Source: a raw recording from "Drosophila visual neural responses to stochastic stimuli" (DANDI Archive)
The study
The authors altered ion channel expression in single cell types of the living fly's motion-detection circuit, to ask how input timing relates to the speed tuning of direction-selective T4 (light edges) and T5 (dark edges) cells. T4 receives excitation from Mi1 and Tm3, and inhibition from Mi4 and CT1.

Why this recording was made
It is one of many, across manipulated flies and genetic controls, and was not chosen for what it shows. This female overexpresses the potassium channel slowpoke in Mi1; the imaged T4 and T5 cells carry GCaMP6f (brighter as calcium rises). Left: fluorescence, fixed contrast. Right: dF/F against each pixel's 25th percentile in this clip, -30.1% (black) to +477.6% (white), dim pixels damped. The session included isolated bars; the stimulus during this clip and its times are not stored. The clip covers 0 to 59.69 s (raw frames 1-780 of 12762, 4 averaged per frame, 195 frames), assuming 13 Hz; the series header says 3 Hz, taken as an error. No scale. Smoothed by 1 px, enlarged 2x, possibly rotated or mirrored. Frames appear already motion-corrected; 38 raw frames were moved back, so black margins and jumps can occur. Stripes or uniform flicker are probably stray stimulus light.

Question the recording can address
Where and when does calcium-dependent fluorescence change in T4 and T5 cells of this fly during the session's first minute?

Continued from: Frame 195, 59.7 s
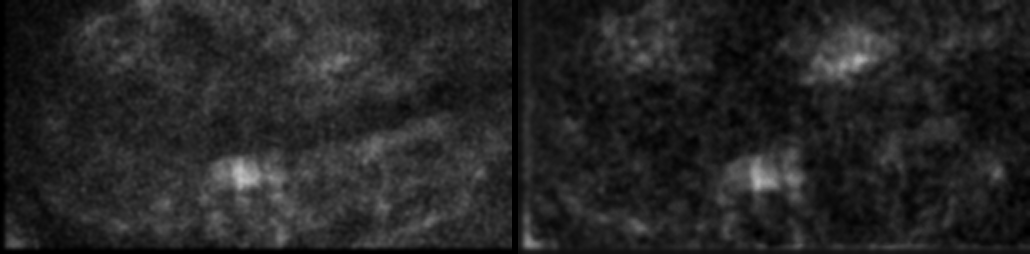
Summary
T4 and T5 compare neighbouring image points to detect moving light and dark edges. Here Mi1, one of T4's excitatory inputs, carries extra slowpoke, which may change its timing. GCaMP6f reports the calcium that follows T4/T5 excitation, with a lag.

The population was near rest at 0 s and gave small local responses from about 7 s. Activity spread along the band beside the dark gap by 10.5 s. Four sweeps followed. The first ran toward the field border in a band about twice as far from the gap (12.3-14.5 s) and saturated the dF/F display; the second repeated it (24.3-26.5 s). The third and fourth ran the opposite way, inward along the band beside the gap (33.5-36.0 and 46.2-48.3 s). All covered about 0.3 of the field width per second, and each ended in near rest. Local responses occurred between them, and the clip closed with a repeat of the 9.2-11.1 s pattern.

Successive activation of nearly stationary processes suggests drive moving across retinotopic columns, probably from a moving bar or edge. Both sweep directions repeated after 12.3 s, and four other flies, two of them genetic controls, showed repeats near that lag, most clearly in three of them. Most strong activity was therefore probably locked to a shared visual stimulus. Tissue movement and refocusing make some steps uncertain.

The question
Partly. The movie shows where and when calcium-dependent fluorescence changes in the combined T4/T5 population. Strong signal was sparse and local at any instant, concentrated in two bands on one side of the gap, with usually weaker activity across it. The clearest evidence is 12.3-13.8, 24.3-25.8, 33.8-35.1 and 46.8-47.7 s, when processes brightened in sequence in both raw fluorescence and dF/F. The dimming at 14.2 and 35.4 s and the onset at 45.8-46.5 s are less secure because the tissue moved.

The movie cannot assign responses to T4 or T5, name the stimulus, or show what extra slowpoke in Mi1 does. That needs the stimulus record, cell identity and a quantitative comparison with control flies.

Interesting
1. Opposite sweeps used different bands: those toward the field border ran about twice as far from the gap as those running inward. They may be layers with opposite preferred directions, as in the lobula plate [PMC5582866]. Confidence in the separation is high, in the layer identity low to moderate. Test: light and dark edges in four directions, with layer-specific markers.

2. The responses take two forms: ordered sweeps, and local responses that fade without recruiting neighbours (56.0-57.5 s). One local group was active at both 31.4 and 56.3 s, so it may be visually driven too. Confidence in the two forms is moderate; in the cause of the local ones, low. Test: align to stimulus times and record in darkness.

3. Some small processes stay visible in raw fluorescence with little dF/F (27.1, 55.4 s). They may express more GCaMP6f, hold higher resting calcium or be autofluorescent. Confidence in high resting signal is fair, in its source low. Test: a calcium-insensitive co-label and indicator-free controls.

